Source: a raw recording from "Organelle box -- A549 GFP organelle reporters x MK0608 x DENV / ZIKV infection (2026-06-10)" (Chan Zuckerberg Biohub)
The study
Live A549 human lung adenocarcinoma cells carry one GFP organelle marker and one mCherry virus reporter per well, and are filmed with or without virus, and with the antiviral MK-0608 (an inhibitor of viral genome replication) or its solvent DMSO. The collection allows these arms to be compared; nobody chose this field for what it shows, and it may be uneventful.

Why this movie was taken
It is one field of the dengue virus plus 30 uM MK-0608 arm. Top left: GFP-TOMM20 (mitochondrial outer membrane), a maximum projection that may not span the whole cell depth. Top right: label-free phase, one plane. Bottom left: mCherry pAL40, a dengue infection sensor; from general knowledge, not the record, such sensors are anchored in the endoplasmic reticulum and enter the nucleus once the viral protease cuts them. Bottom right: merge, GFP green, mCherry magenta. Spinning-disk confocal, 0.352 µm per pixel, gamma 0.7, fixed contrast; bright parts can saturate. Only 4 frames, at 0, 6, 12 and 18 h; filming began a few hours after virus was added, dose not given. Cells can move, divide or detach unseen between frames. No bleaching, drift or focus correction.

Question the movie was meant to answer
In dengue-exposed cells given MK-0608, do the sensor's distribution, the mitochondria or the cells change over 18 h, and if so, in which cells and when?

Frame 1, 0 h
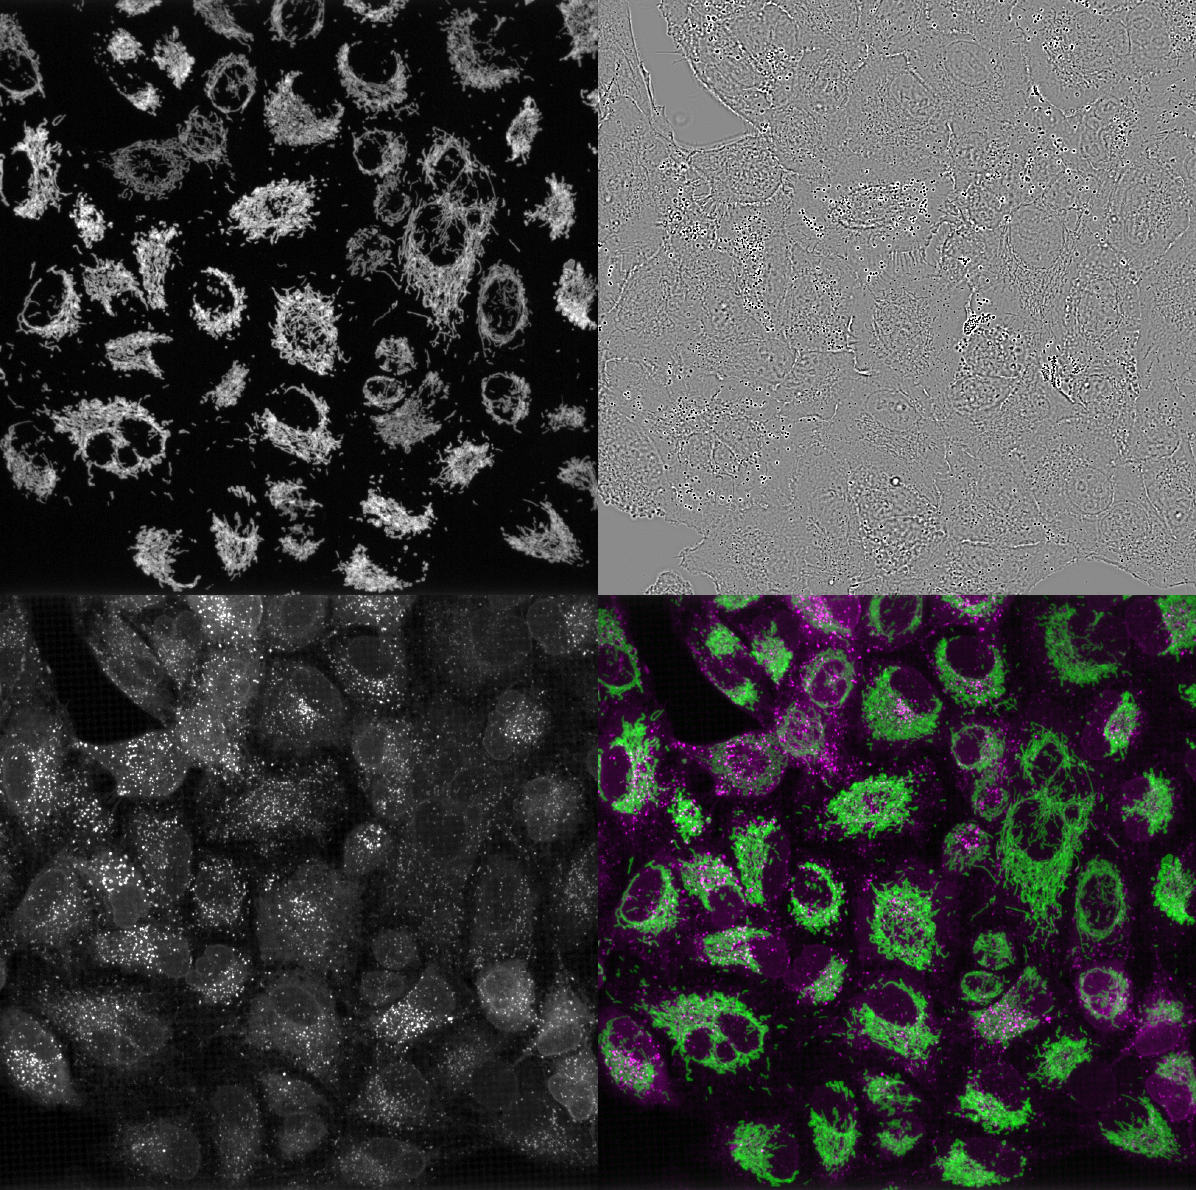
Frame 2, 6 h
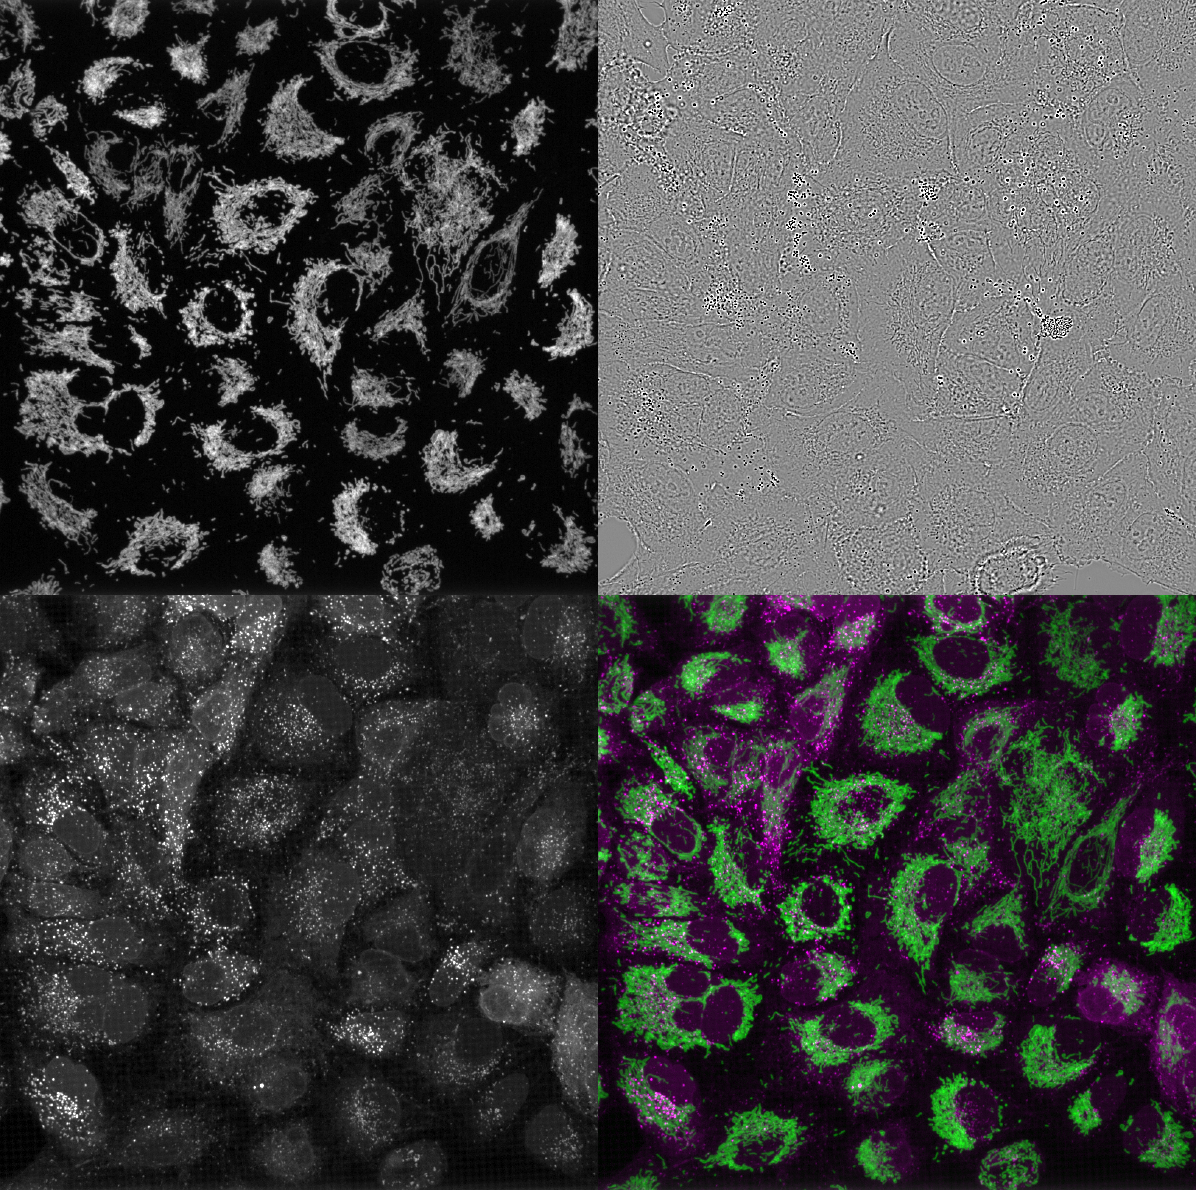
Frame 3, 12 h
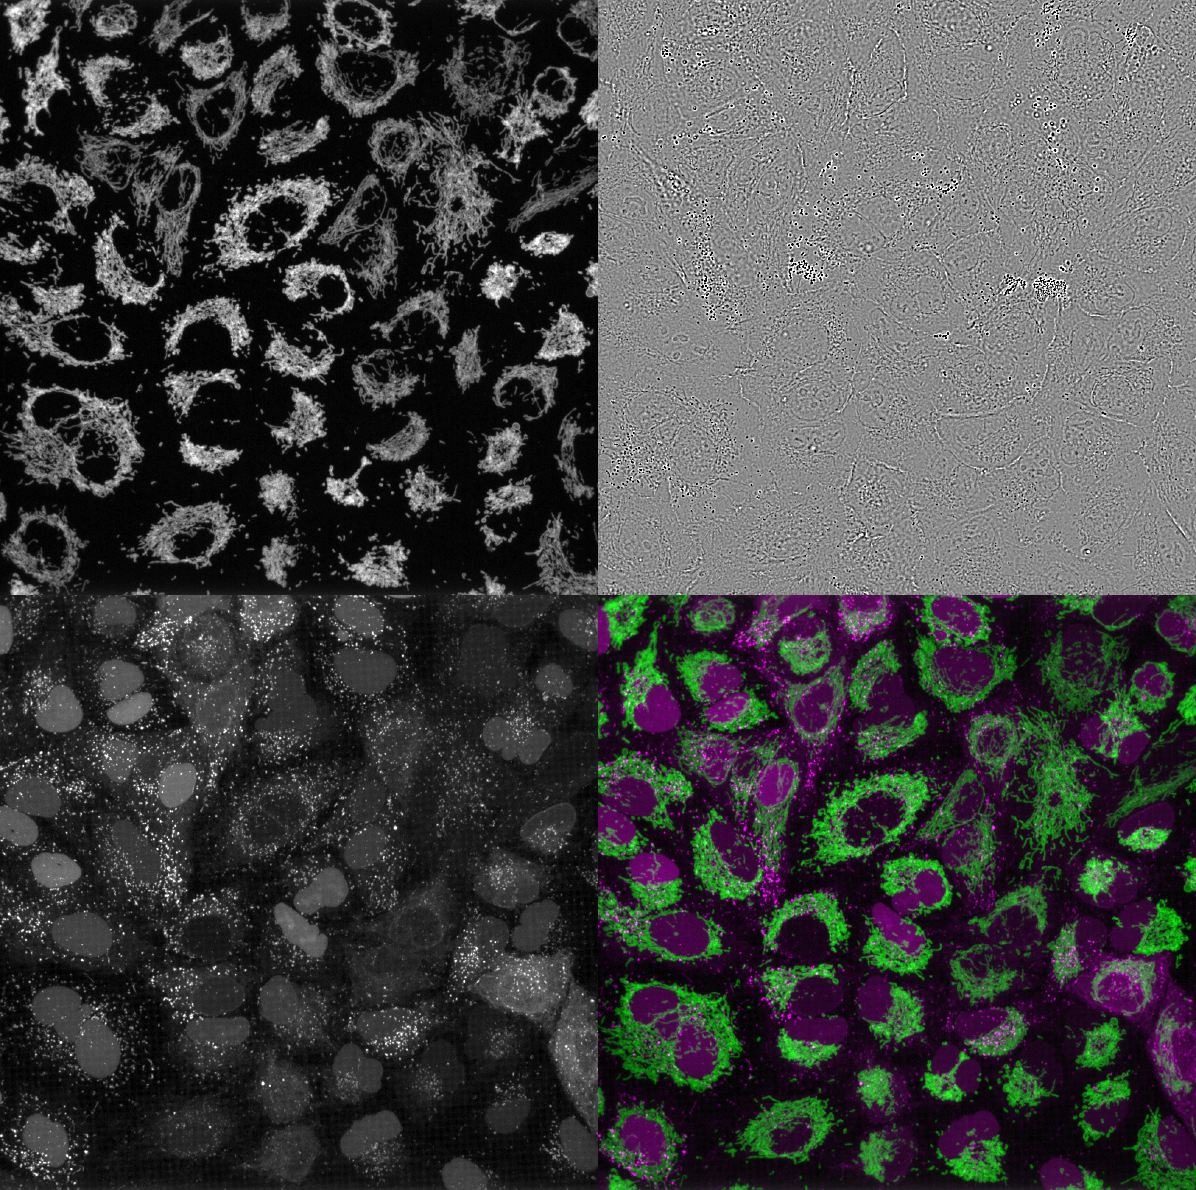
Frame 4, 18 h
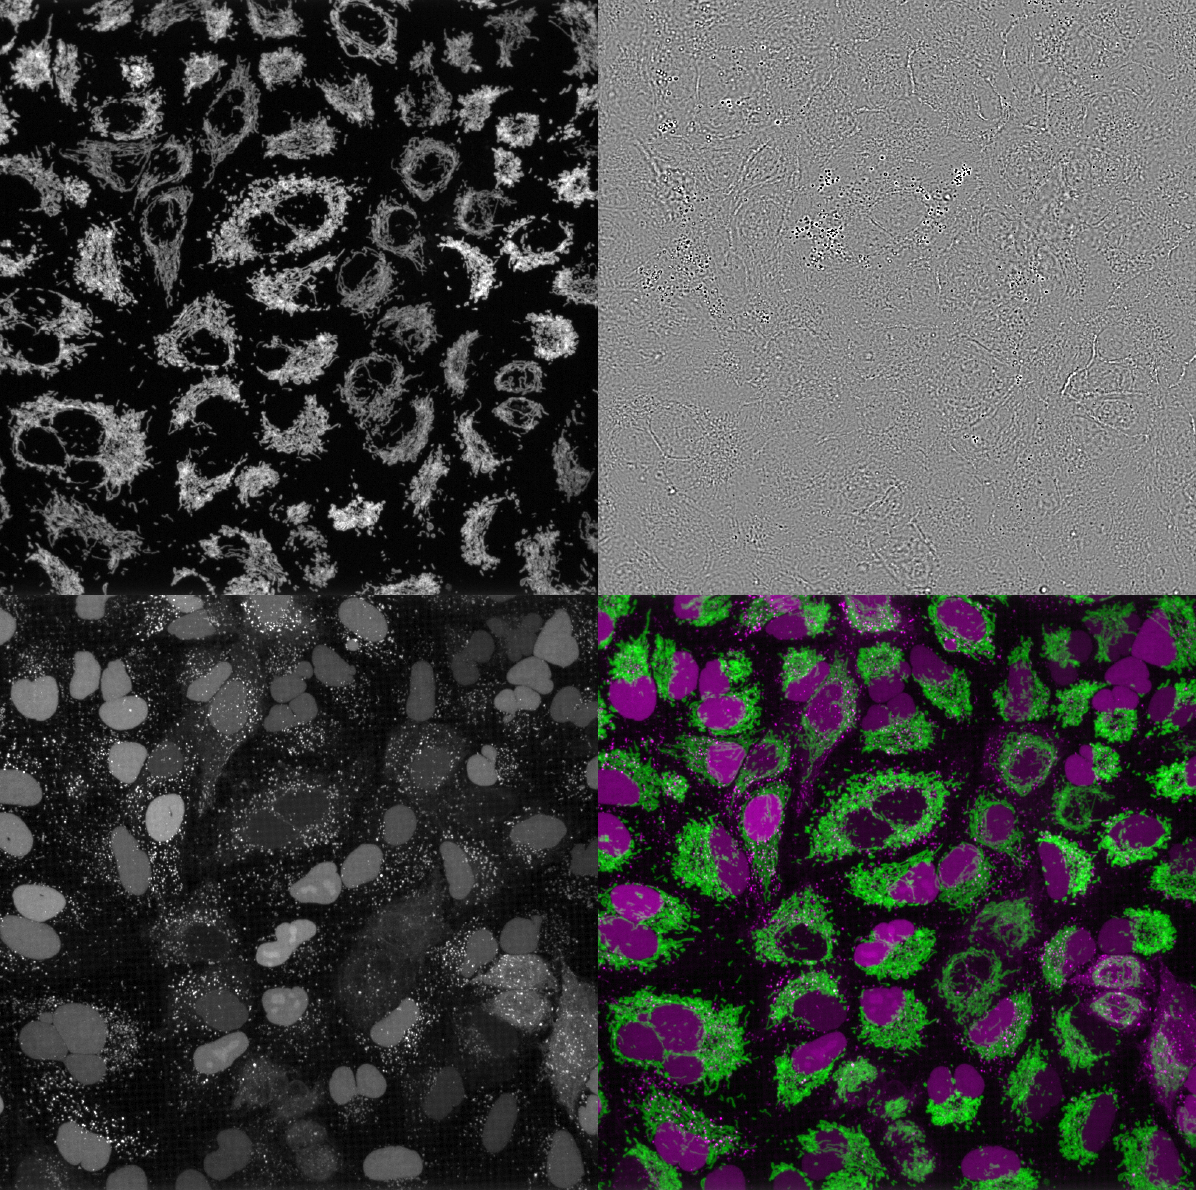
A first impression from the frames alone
Under MK-0608, sensor entry into nuclei is late but steep, as if viral activity is postponed rather than held at a low plateau. Seen: nuclei look unfilled at 0 and 6 h, many fill by 12 h, and most are filled by 18 h (bright nucleus-sized areas 2, 2, 10, 25). The notes give an earlier rise in solvent-treated dengue fields and none in uninfected wells. A second field of this treated well gave 1, 2, 2, 19, so onset varies within one well by about one frame interval, as much as the apparent drug delay. Inference: leaky replication, falling drug activity or slow translation of incoming genomes could each produce this. Rising counts alone cannot separate them, because cleaved reporter accumulates in nuclei and a fixed threshold sharpens the apparent onset.

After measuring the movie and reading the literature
MK-0608 well: dengue sensor fills nuclei later
In 3 of 3 filmed fields of one dengue-infected well given 30 µM of a drug that blocks viral genome copying, the infection sensor still filled most nuclei by 18 hours, roughly 6 to 10 hours behind 2 of 2 fields of one untreated infected well, no more steeply, and with a faint rise already measurable at 6 hours.

What cannot be tested comes first. There is one well per arm, and no viral RNA, NS3, drug dose series or frames between 6 h steps. The cause of the delay, and whether viral activity is postponed or held low, are therefore open.

What is seen is clear. The sensor is thought to leave the endoplasmic reticulum for the nucleus when the dengue protease cuts it (general knowledge; same design in PMC9640912). Nuclei are mostly unfilled at 0 and 6 h, and most fill by 18 h, in 3 of 3 fields of the drug well: 4, 5, 32, 47; 5, 4, 24, 40; 1, 5, 32, 37 filled nuclei. In 2 of 2 DMSO fields 31 and 32 are filled by 6 h. One uninfected, drug-treated field gives 0-4. The cytoplasm empties as nuclei fill and stays nearly full without virus.

Three parts of the first reading fail. Onset is not a frame apart within the well; a high brightness threshold made it look so. The early period is not silent: at 6 h, 37 of 78 nuclei across the drug fields exceed a nucleus/cytoplasm ratio of 1.1, against 1 of 28 uninfected. The rise is not steeper than in DMSO.

The lag is 6.0 to 8.5 h at 12 h and 7.0 to 10.5 h at 18 h, as medians of four measures. The simplest account, inferred, is incomplete inhibition: reported EC50s are 5-15 µM, and cytoplasmic loss accelerates in 3 of 3 drug fields. Translation of incoming genomes is a rival; in yellow fever virus it plateaus by 7 h, which fits the acceleration poorly. A well difference is also possible.

Measurements against my reading: D2_3 has the weakest 6 h rise (7 of 26; p=0.056 in one setting), one of two followed cells shows none, two drug fields are already slightly above the uninfected field at 0 h, and single-pair lags at 18 h range from 0.0 to 12.6 h. Nuclei were placed by hand, unblinded.

Could the processing produce it? Gamma was reversed and contrast is fixed and shared. The record does not say whether the sensor panel is projected; light from cytoplasm above or below the nucleus could bias ratios, but equally in the uninfected field, which stayed flat. Frames 6 h apart can make any curve look steep, as a toy model shows.

A delay by a partly suppressive inhibitor is expected pharmacology. What is left as new beyond PMC9640912 and PMC4862633 is only this per-cell timing in A549, so interest is modest.

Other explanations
1. Translation of incoming genomes with replication blocked. For: a replication-defective yellow fever reporter is detectable at 30 min, plateaus by 7 h and persists to 24 h (PMC7157815); an accumulating sensor would keep filling; the early rise fits. Against: loss rate accelerates after 6 h in 3 of 3 fields, where a plateau predicts a steady rate. Deciding test (replication-dead genome, strand-specific RNA) cannot be run here. About 20%.
2. Well difference (virus dose, density, timing) rather than drug. For: one well per arm, different cell density, slightly different 0 h ratios. Against: 3 of 3 and 2 of 2 fields agree within wells, which does not test between wells. About 20%.
3. Fading drug and rebound. For: acceleration after 6 h. Against: activity already rising by 6 h. Untested. About 5%.
4. Drug-caused leak, bleaching or display. Against: uninfected+drug stays flat (0-4 outlines; ratio 0.78 to 0.80). The threshold does create the apparent within-well onset difference.
Postponed versus low plateau: in a toy model a constant low rate after a lag (0, 0.04, 0.41, 0.58), a slow linear rise (0, 0.13, 0.39, 0.64) and an exponential (0, 0.05, 0.21, 0.61) all look late at 6 h sampling. Nuclear filling alone cannot decide.

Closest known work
Nearest: PMC9640912 (passages read): ER-anchored, NS2B3-cleaved reporter that moves to the nucleus, live dengue infection, onset about 8 h post-infection and rising. Same readout; U2OS cells, and no polymerase inhibitor in the passages I read. Left as new: only the per-cell sensor timing under MK-0608 in A549.
PMC4862633 (passages read): same drug (7DMA) against Zika in Vero; addition can wait to about 10 h without much loss; EC50 5-15 µM across flaviviruses. Endpoint assays, no live sensor.
PMC12737359 (passages read): 7DMA at 50-100 µM lowers Usutu virus load 10-100-fold, i.e. incomplete suppression. Other virus and readout.
PMC7157815 (passages read): translation of incoming yellow fever genomes without replication; basis of rival 1.
PMC4976923 (passages read): dengue polymerase inhibitors and replicons, luciferase endpoints.
PMC11271582 (passages read): dengue NS4B inhibitor; no live sensor kinetics in those passages.
PMC12336820 (abstract only, not opened): subcellular determinants of reporter cleavage.

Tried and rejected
The first segmentation outlined perinuclear puncta and found 9-18 false nuclei in uninfected frames; rejected. The second gives 0-4 there but misses some touching or lobed nuclei, so counts are not fractions of all cells. The first N/C script stopped on a scipy option and was rerun; six parameter sets, including jittered positions, were then tried. In one of them D2_3 did not pass 0.05 (p=0.056). Lag from interpolated integrated means alone (7.5 and 9 h) was replaced by four measures with pair ranges. Two multinucleate cells followed by eye rose 68, 84, 174, 208 and 61, 52, 84, 184, the second without a rise at 6 h; too few for kinetics. One requested paper id was not in the collection. Searches for a polymerase inhibitor with a live translocation sensor found no match.

